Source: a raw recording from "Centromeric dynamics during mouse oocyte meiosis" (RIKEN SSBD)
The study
The dataset holds confocal time-lapses of mouse oocytes in meiosis, on SUMO, PIAS ligases, Sgo2 and PP2A at centromeres, and on centromeric cohesion.

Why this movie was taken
It is one of several recordings of oocytes expressing mNeonGreen-PIAS1(dn)-CENP-C, listed beside others expressing mNeonGreen-CENP-C without the ligase part, presumably the control. PIAS1(dn) is the dominant-negative C350S form of this SUMO ligase; fusing it to the centromere protein CENP-C is presumably meant to bring it to centromeres. Left panel: fluorescence, a maximum projection of 10 planes 2.7 µm apart; green is the fusion, magenta is H2B-mCherry (chromosomes). Right panel: transmitted light, middle plane only. Field 30 µm, 0.068 µm per pixel; 59 frames about 15 min apart, 0 to 872.7 min. The stage at the first frame is not recorded. Depth is lost in the projection, the field covers only part of the oocyte, and jumps of the whole field are probably the microscope re-centring. Images are smoothed (gamma 0.8) with one fixed contrast per channel, so a weak channel can show mostly background; bleaching is uncorrected.
Question the movie was meant to answer (inferred): how do the chromosomes and the green fusion behave over time in an oocyte expressing PIAS1(dn)-CENP-C?

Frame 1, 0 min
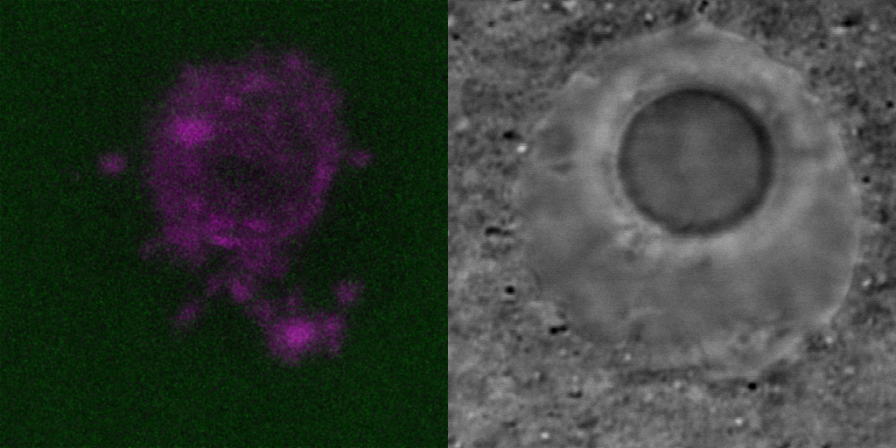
This mouse oocyte is still in prophase of meiosis I. Its nucleus, the germinal vesicle, is intact: in transmitted light a smooth nucleoplasm about 23 µm across excludes the granular cytoplasm and holds one large, dense nucleolus of about 10 µm. H2B-mCherry shows much of the chromatin wrapped around that nucleolus as an uneven shell, with further clumps in the nucleoplasm and toward the nuclear edge. A perinucleolar shell is typical of fully grown, transcriptionally quiet oocytes, although the outlying clumps make this one less tidy than the classic ring.

In mouse oocytes generally, a fall in cAMP lets CDK1 become active, the envelope breaks down, and homologues joined by crossovers and cohesin condense into 20 bivalents. A spindle aligns them. Separase then cuts arm cohesin, while Sgo2 and PP2A protect centromeric cohesin so that sister chromatids stay paired until meiosis II.

The experiment asks whether a ligase-dead PIAS1, brought to centromeres by CENP-C, disturbs this sequence, presumably by blocking local SUMO addition. The fusion is already present, but mostly outside the nucleus: its haze is about twice as strong in the cytoplasm as over the nucleus, and no centromeric foci stand out. Oocytes expressing CENP-C alone do show bright nuclear foci at this stage, so the added PIAS1 part, or the way this protein was expressed, probably keeps it from entering the nucleus.

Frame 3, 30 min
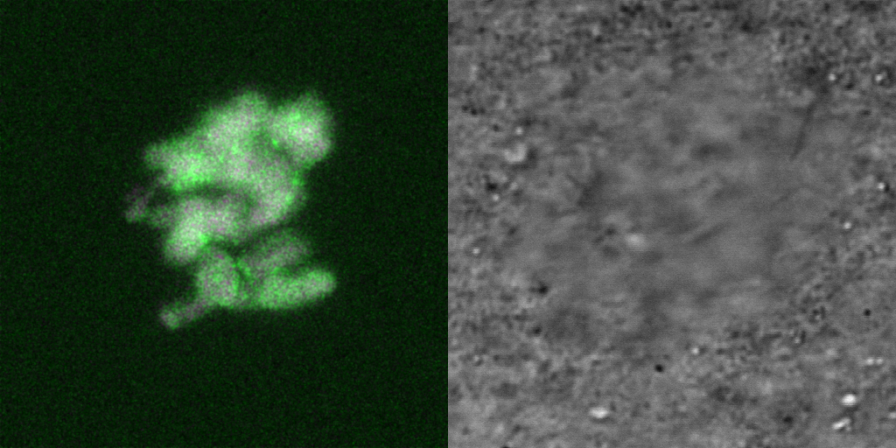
The oocyte has resumed meiosis: CDK1 has presumably become active. By 15 min the smooth nuclear boundary and dense nucleolus have gone, leaving a granule-poor area, while the chromatin has drawn into tangled strands, still partly ring-shaped where the nucleolus sat. By 30 min it has compacted into thick, crowded, rod-like bodies, probably condensing bivalents, though too overlapped to count. Condensin probably drives this shortening.

Envelope breakdown also gives the fusion access to the chromatin. At 15 min its haze has evened out across the former nucleus, without yet marking chromatin. By 30 min it coats nearly all of the chromatin, with only a few brighter spots that could be centromeres, and the haze around it has begun to fall. A waiting cytoplasmic pool that binds once the nucleus opens therefore explains the abrupt rise better than new synthesis or a changed acquisition setting.

The ligase-dead PIAS1 is thus not confined to centromeres here. Oocytes expressing CENP-C alone also gain a brief whole-chromosome coat after breakdown, so excess CENP-C is enough to explain the spread, although PIAS1's DNA-binding SAP domain could add to it.

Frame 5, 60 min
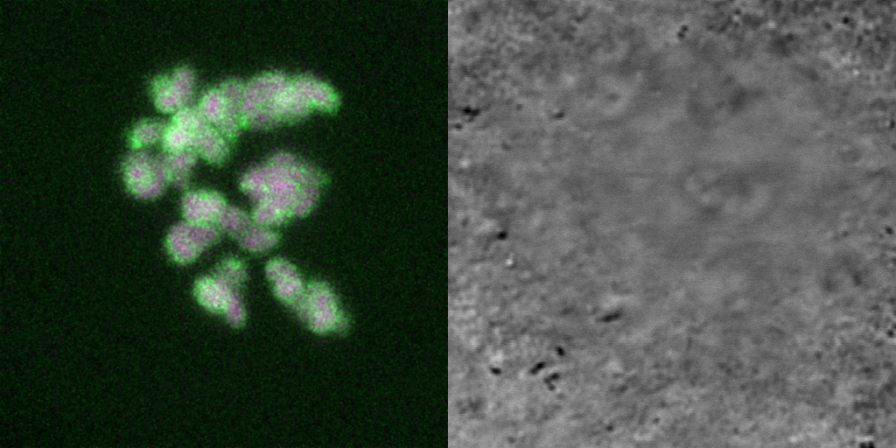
The chromosomes are individualizing and spreading apart, as expected in early prometaphase I. At 45 min the chromatin was still packed into a few thick masses within about 13 by 14 µm. By 60 min it has resolved into roughly a dozen distinguishable bodies and clusters, many 2-3 µm across, over about 16 by 18 µm. Continued condensation probably separates the bivalents, while early microtubules may push them outward, as in other mouse oocytes. No microtubules are labelled, and transmitted light shows only a granule-poor area without a clear spindle. Overlap still prevents a count of 20 or any check of homologue pairing.

The fusion still coats whole chromosomes, now often as a rim around H2B-richer interiors, suggesting a surface-enriched pool rather than centromere-restricted binding. This coat peaks at 45 min and has lost about 30% by 60 min. H2B over the same chromosomes falls by only about 6%, so easing overlap in the projection cannot account for the drop, and the arms have probably begun to shed the fusion. The ligase-dead PIAS1 may nevertheless still be affecting SUMO along arms as well as at centromeres.

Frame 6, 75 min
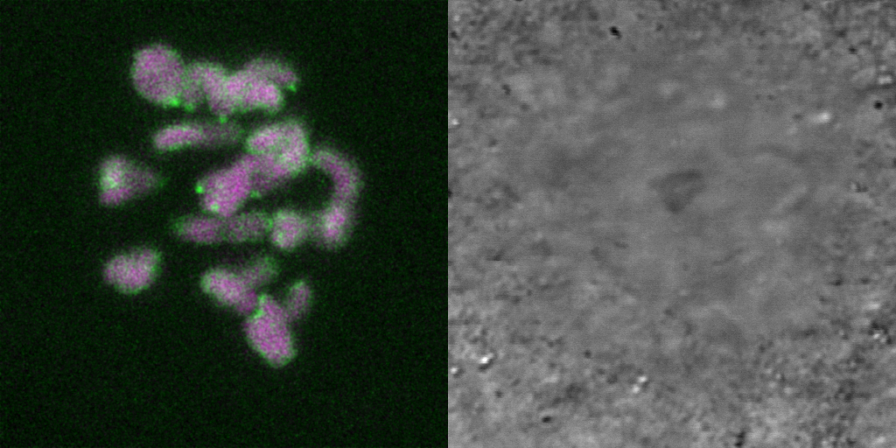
The fusion is shifting toward a centromere-like pattern as prometaphase I proceeds. Its coat has faded over most chromosomes, so H2B dominates, while compact foci about half a micron wide now stand out at chromosome edges and ends. Mouse centromeres lie near chromosome ends, so these are probably centromeres, though without a kinetochore marker, and with depth collapsed, I cannot assign foci to sisters or homologues. Since 60 min the coat has lost about another 40%, whereas H2B over the same chromosomes has changed by about 5% and the brightest foci have not dimmed. Arms are therefore losing the fusion selectively; bleaching would have dimmed the foci too.

CENP-C's centromere affinity may be winning over weaker arm binding: in chicken cells, CDK1 phosphorylation promotes its binding to CENP-A nucleosomes and it stops exchanging during mitosis (PMC8942963). A faint arm coat remains, so SUMO effects there are still possible.

The chromosomes have spread further, to about 17 by 21 µm, with several elongated bodies now distinct. Early microtubule forces could contribute, but no metaphase plate has formed.

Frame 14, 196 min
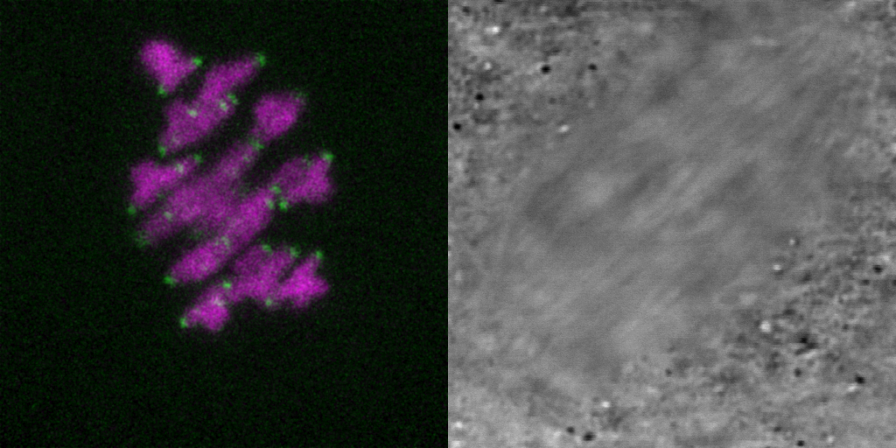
The bivalents are coming under tension on a bipolar spindle and gathering into a broad equatorial belt, a typical prometaphase I step in mouse oocytes. From 120 min the chromosomes lie parallel to faint streaks in transmitted light, probably spindle fibres, with fusion foci at their tips facing both poles. Homologous centromeres are therefore probably being pulled in opposite directions while crossovers and arm cohesin hold them together, though projection prevents pairing foci bivalent by bivalent. Two chromosomes lay apart at 120-135 min; only one did at 150-181 min, and by 196 min it nearly abuts the belt. The belt stays loose, so there is no tight metaphase plate, and no separation is visible.

The arm coat has nearly vanished while the foci persist, which favours selective loss from arms over bleaching alone. The ligase-dead PIAS1 is now largely centromeric, so any later effect can be linked more closely to centromeres. At this stage it has not visibly prevented congression.

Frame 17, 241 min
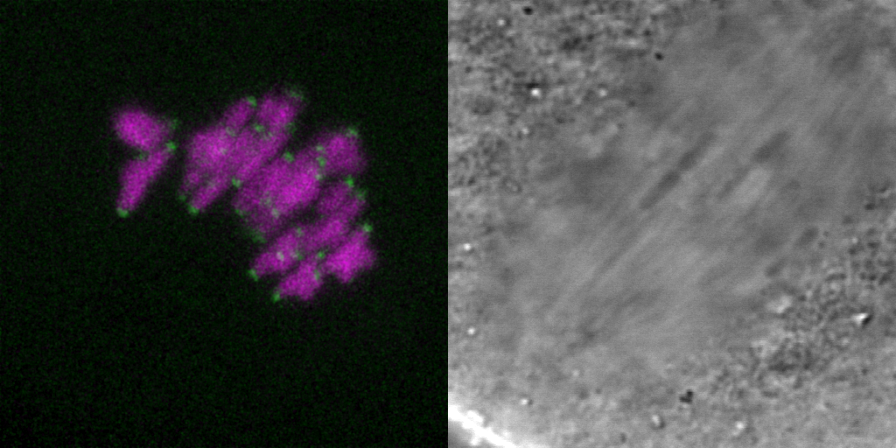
The oocyte is still in prometaphase I, with bivalents stretched between opposing spindle forces and repeatedly repositioned rather than locked into a tight plate. Most elongated bodies stay parallel to the streaks in transmitted light, with fusion foci at both ends. At 226 min two bodies lay displaced toward one pole; by 241 min that side is more compact, so chromosomes are probably still oscillating or correcting attachments, although 15 min sampling prevents tracking each one. No homologue separation is visible.

The apparent outlier did not join the belt as I suggested at 196 min: a clear gap reopened by 211 min, and it now sits beside another bivalent at the belt's rim. Through 226 min its two foci lay along the spindle axis with its chromatin bulging outward, suggesting a bioriented bivalent at the spindle edge rather than one left at a pole.

The foci persist without a renewed arm coat. Mouse oocytes normally spend hours in this phase, so the loose belt alone is not evidence of PIAS1(dn) disruption.

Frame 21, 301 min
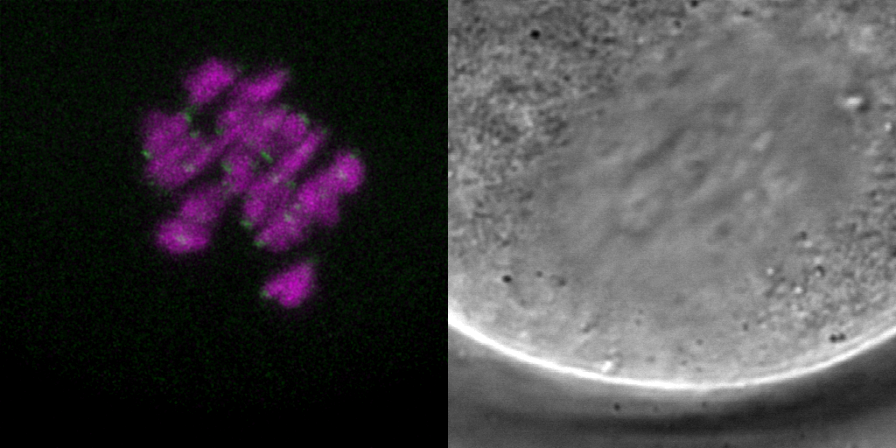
The oocyte is still in prometaphase I, and its spindle is probably drawing closer to the cortex. The gap from belt centre to oocyte edge shrinks from roughly 20 to 14 µm, mostly between 256 and 271 min. In mouse oocytes, actin normally moves the spindle off-centre before polar body extrusion. Here, a change in focal plane or a rolling oocyte could mimic part of the approach, since re-centring alone would not alter this distance.

The bivalents keep shifting without forming a tight plate. The earlier rim outlier abuts the belt at 286 min, while another body on the opposite rim separates from it and remains apart at 301 min. That body's foci, clearest at 286 min, lie roughly along the spindle axis, so it too may be a bioriented edge bivalent.

At 301 min the tip foci look weaker, but the cytoplasmic haze and H2B dim in the same frame while about as many foci can be found as at 286 min, so attachments need not have changed. The transmitted-light streaks look wavier, perhaps because the spindle has tilted in depth. No homologue separation is visible, so arm cohesion probably still holds.

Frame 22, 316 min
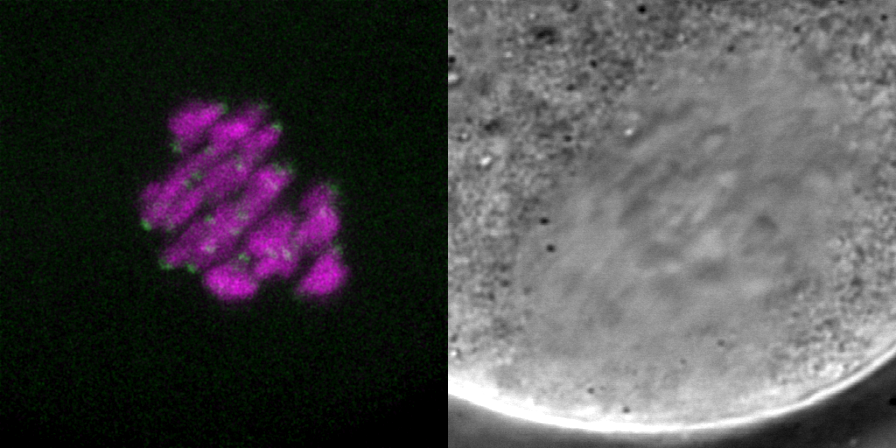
The bivalents are clearly stretched along the spindle axis, in a more orderly prometaphase belt. At 316 min most chromosome bodies lie in parallel rows, and fusion foci cap tips facing both poles. The foci, the cytoplasmic haze and H2B all brighten together relative to 301 min, so the weaker foci then were mostly a dim frame and not lost attachments; the more regular rows are a real rearrangement, or a spindle less tilted in depth. Some rows are about 10 µm long with foci midway, so they probably contain overlapping bivalents rather than single overstretched ones.

The rim body has moved back to within a narrow gap of its neighbours, so its displacement was transient, as expected of bivalents still adjusting their positions. The belt remains staggered, and no separating sets are visible, so homologues probably remain linked.

The spindle's approach to the cortex did not continue: its belt still lies about 15 µm from the oocyte edge. Centromeric PIAS1(dn) still has not visibly prevented pole-directed alignment.

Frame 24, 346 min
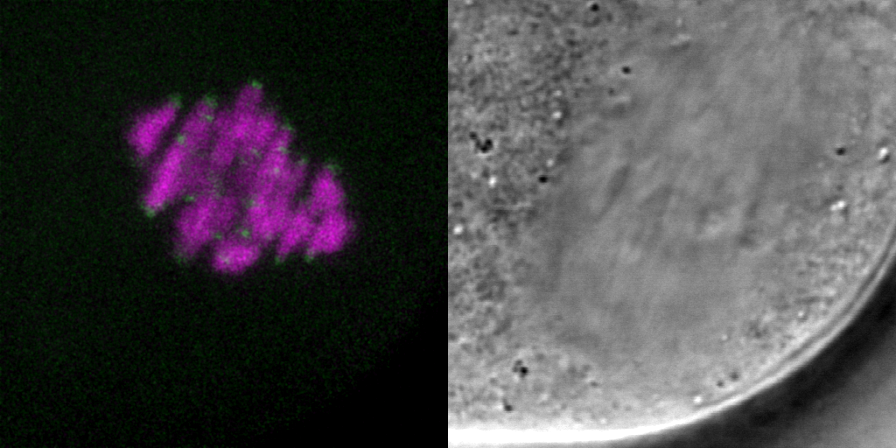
The oocyte is still in prometaphase I, with bivalents held under opposing pull in a broad, staggered belt. Fusion foci still cap tips facing both poles at 346 min, so the ligase-dead PIAS1 remains at centromeres while the homologues appear attached and linked.

The two rims behave differently. On one, a body opens a clear gap from the belt at 331 min and stays just apart at 346 min, with a focus visible at only one tip, so its biorientation is uncertain. On the opposite rim, spaced-out bodies close up with their neighbours by 346 min. This suggests continued local adjustment rather than progress to a tight plate.

The bivalents and the nearest stretch of oocyte edge turn the same way by roughly similar amounts, so the oocyte has probably rolled, rather than the spindle rotating inside it. The belt centre stays about 14-15 µm from that edge, with the spindle axis roughly parallel to it: no cortical migration is evident, and no homologues have separated.

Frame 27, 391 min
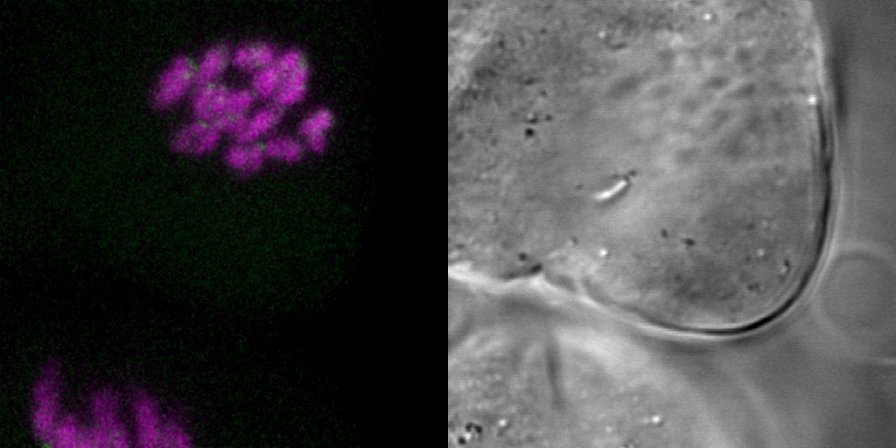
The oocyte has gone through anaphase I and is dividing: homologues have been pulled to opposite poles, presumably because APC/C activated separase, which cut arm cohesin. At 361 min the bivalents were still a staggered belt. By 376 min most were drawn into long parallel bodies, while two fainter, small ones lay beyond the belt on opposite pole sides. One bears a faint focus at its poleward end, as a homologue pulled by its centromere would, so they may be one bivalent that split early; two univalents remain possible.

At 391 min two chromosome sets lie over 20 µm apart, and a membrane cleft divides the cytoplasm between them. No lagging chromatin is visible, although the lower set is cut off.

PIAS1(dn) at centromeres therefore did not block homologue separation, which came about 6 h after envelope breakdown; 7-9 h was reported in another mouse oocyte system (PMC6168559). Two other oocytes expressing this fusion also divided, whereas three expressing CENP-C alone stayed in meiosis I throughout their recordings. The contrast is clear, but CENP-C alone may itself delay anaphase, so it does not show that PIAS1(dn) hastens it.

Fusion foci persist faintly, too weakly to show whether sisters stay paired. With the spindle parallel to the cortex, the division may produce an unusually large polar body: such spindles cleave almost symmetrically if they neither migrate nor protrude (PMC6168559). Both compartments leave the field.

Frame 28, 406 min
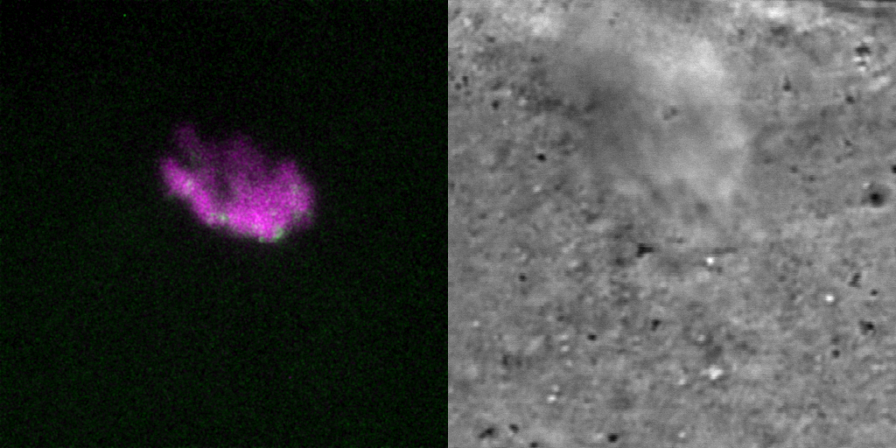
The separated homologues are now gathering into one compact, cup-shaped mass, as expected of late anaphase to telophase I. The field has shifted, so this is probably the set cut off at 391 min: its fingers of chromatin point the same way, toward the presumed division plane. The other set is out of view, so the tighter shape cannot be read as compaction of the set seen well before.

Fusion foci lie mainly along the convex edge, with arms trailing on the other side. In telocentric mouse chromosomes, this fits centromeres leading to the pole, carrying the ligase-dead PIAS1 with them. Crowding prevents checking whether sisters remain paired, the key test of centromeric cohesion.

A smooth, granule-poor region overlaps the mass and extends past its arm side, probably remaining spindle. Granular cytoplasm fills most of the field beyond the pole, so this set probably stays in the larger compartment, but neither cell outline is visible enough to judge the polar body's size.

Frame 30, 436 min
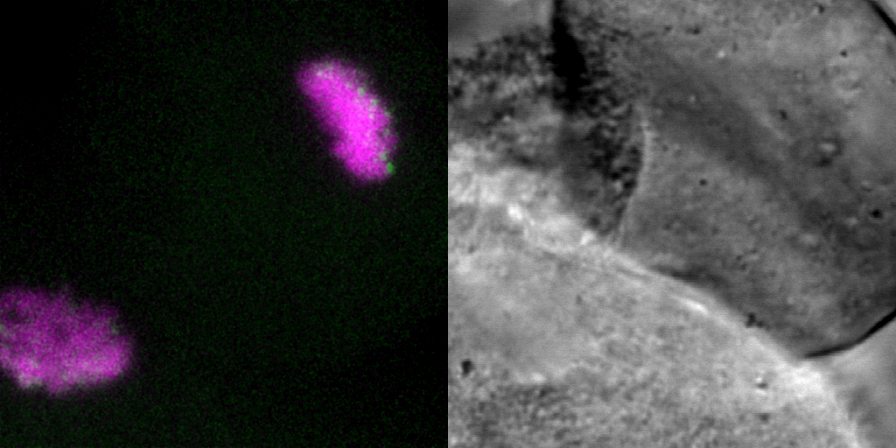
Cytokinesis now appears complete, or nearly so, and each homologue set sits in its own compartment. At 436 min the sets lie about 24 µm apart with continuous membrane between them in the plane shown. Any remaining midbody bridge could lie outside that plane.

The set followed since 406 min has lost most of its trailing fingers of chromatin, so the arms have probably drawn in. It lies in the granular compartment, fitting the earlier guess that it stays in the oocyte. Its partner forms a dense bar about 9 µm long in a smoother compartment, probably the polar body. That compartment measures at least 17 by 23 µm but still leaves the field, so abnormal size remains unproven.

Fusion foci line the polar body set's side facing away from the division plane, and some mark the corresponding side of the oocyte set. This strengthens the centromere-leading interpretation and shows that PIAS1(dn)-CENP-C stays centromeric through division. Sister pairing remains unresolved, and neither set shows a nuclear envelope, consistent with oocytes normally going directly into meiosis II.

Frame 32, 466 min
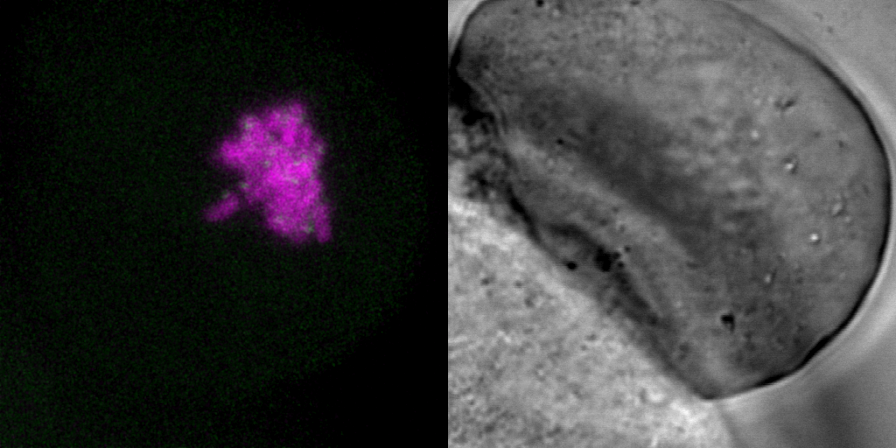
Both homologue sets appear to be loosening after telophase instead of rebuilding nuclei. In the polar body, the dense bar, about 9 by 4 µm at 436 min, begins to break up by 451 min. By 466 min it has become an irregular cluster about 9 by 8 µm, with a short rod jutting toward the oocyte. Tilting of a flat plate could explain much of the widening, but the rod suggests that chromosomes are also separating from one another while still condensed. CDK1 reactivation after meiosis I normally keeps chromatin condensed.

Faint fusion foci are now scattered through the polar body cluster, so its centromeres no longer share a pole-facing edge; tilting could contribute. Sister pairing remains unresolved. The oocyte set formed a partial ring at the field edge at 451 min, then left view, so its meiosis II assembly cannot be followed.

More of the polar body is now visible, at least 28 by 20 µm. This looks large for a mouse first polar body, supporting the earlier suspicion. It fits the near-symmetrical cleavage reported when a spindle lying along the cortex neither migrates nor protrudes (PMC6168559), though this one oocyte cannot tie the failure to the fusion.

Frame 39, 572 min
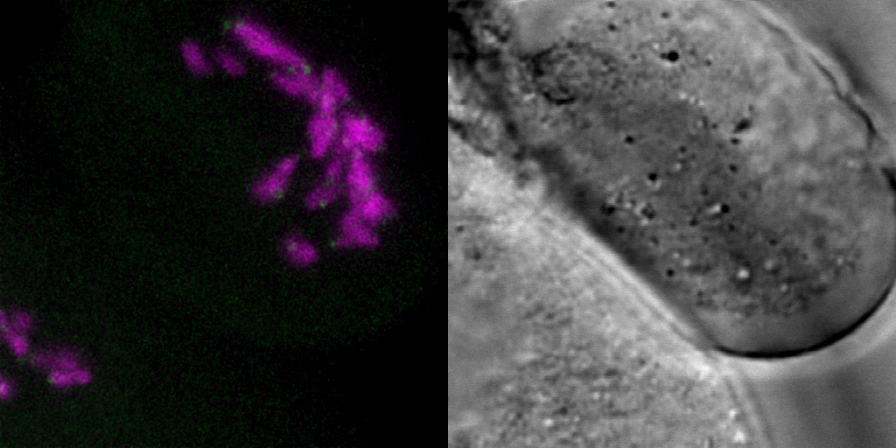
The polar body's chromosomes have dispersed while staying condensed, as expected if CDK1 activity persists without a spindle able to hold them together. They first narrow into a slanted band, about 13 by 5-6 µm by 497 min, so tilting probably did explain much of the widening at 466 min. Between 497 and 542 min the band breaks apart and lengthens to about 17 µm. By 572 min separate bodies form a loose arc about 17 µm long and 9 µm across. It lies on the side away from the oocyte, with its hollow side facing the oocyte and several bodies left inside it. From 542 min the arrangement barely changes, so dispersal has slowed.

Faint fusion foci sit at the tips of some bodies, so PIAS1(dn)-CENP-C remains at centromeres. The unbound fusion does not: since 466 min the haze in the polar body's cytoplasm has roughly halved, while the oocyte's has not fallen. The polar body may be degrading the protein without making more, or leaking it. These bodies could be paired sisters or single chromatids; overlap and weak foci prevent telling early cohesion loss from scattering of intact pairs.

Part of the oocyte set is back in view, condensed and in several pieces. Too little shows to judge its meiosis II alignment. Neither set shows a nucleus re-forming.

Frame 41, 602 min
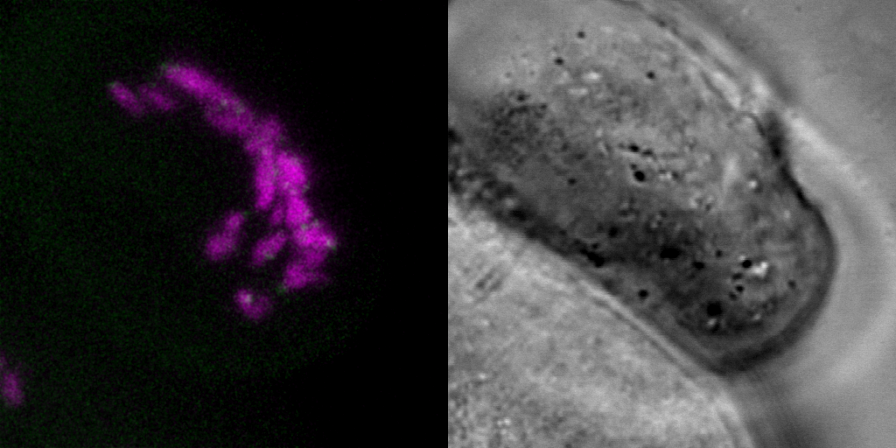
The polar body's chromosomes have stopped dispersing. The arc and the bodies left inside it keep nearly the same relative positions through 602 min, moving as a unit with the field shift. Without detectable rearrangement, there is no sign of a spindle working on them, yet they stay condensed, so CDK1 activity probably persists there. The arc runs a few µm beneath the outer membrane.

PIAS1(dn)-CENP-C foci remain at several tips, but they still do not separate sister pairs from single chromatids.

The oocyte's own chromosomes are less settled. At 587 min, at least three separate bodies span roughly 8 µm, rearranged since 572 min, so the visible ones are not in a tight meiosis II plate. This could be ongoing prometaphase II, a tilted spindle or scattering; by 602 min all but one have left view. The polar body's outer membrane also looks indented, which may be shape change or a different focal plane.

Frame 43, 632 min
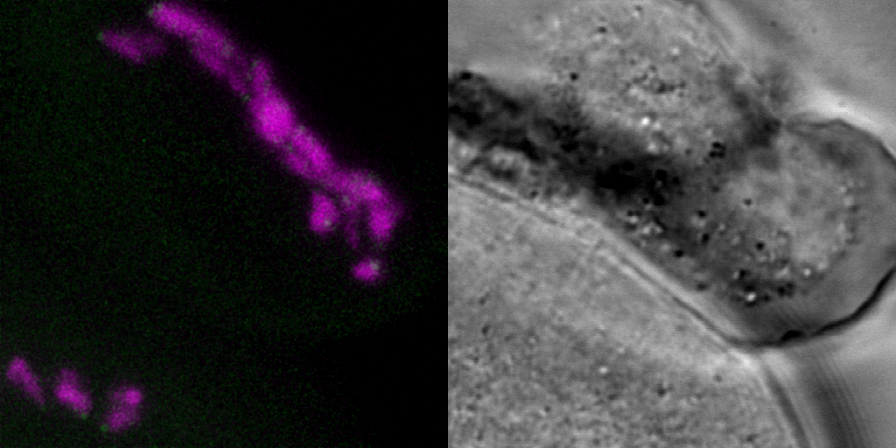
The polar body is changing shape and drawing its condensed chromosomes out with it. The indentation noted at 602 min is a real inward fold: it deepens through 617 min, and a rounded lobe swells beyond it, past the field edge by 632 min. Meanwhile the chromosome arc straightens and lengthens from about 17 to 22 µm, threading beneath the fold with several bodies inside the lobe's granule-poor area. The lull I reported was therefore only a pause. Contraction of the actomyosin cortex probably drives the fold, with the resulting cytoplasmic flow carrying the chromosomes; Ran-GTP from chromatin near the membrane could promote it. Spindle forces are a less likely alternative, since no two sets are separating. A rolling polar body could add to the apparent change.

As the oocyte's own set comes back partly into view, three separate condensed bodies form a spaced row about 8 µm long. This is still not a tight meiosis II plate, but others may lie outside the field. PIAS1(dn)-CENP-C foci are too faint to show sister pairing in either set.

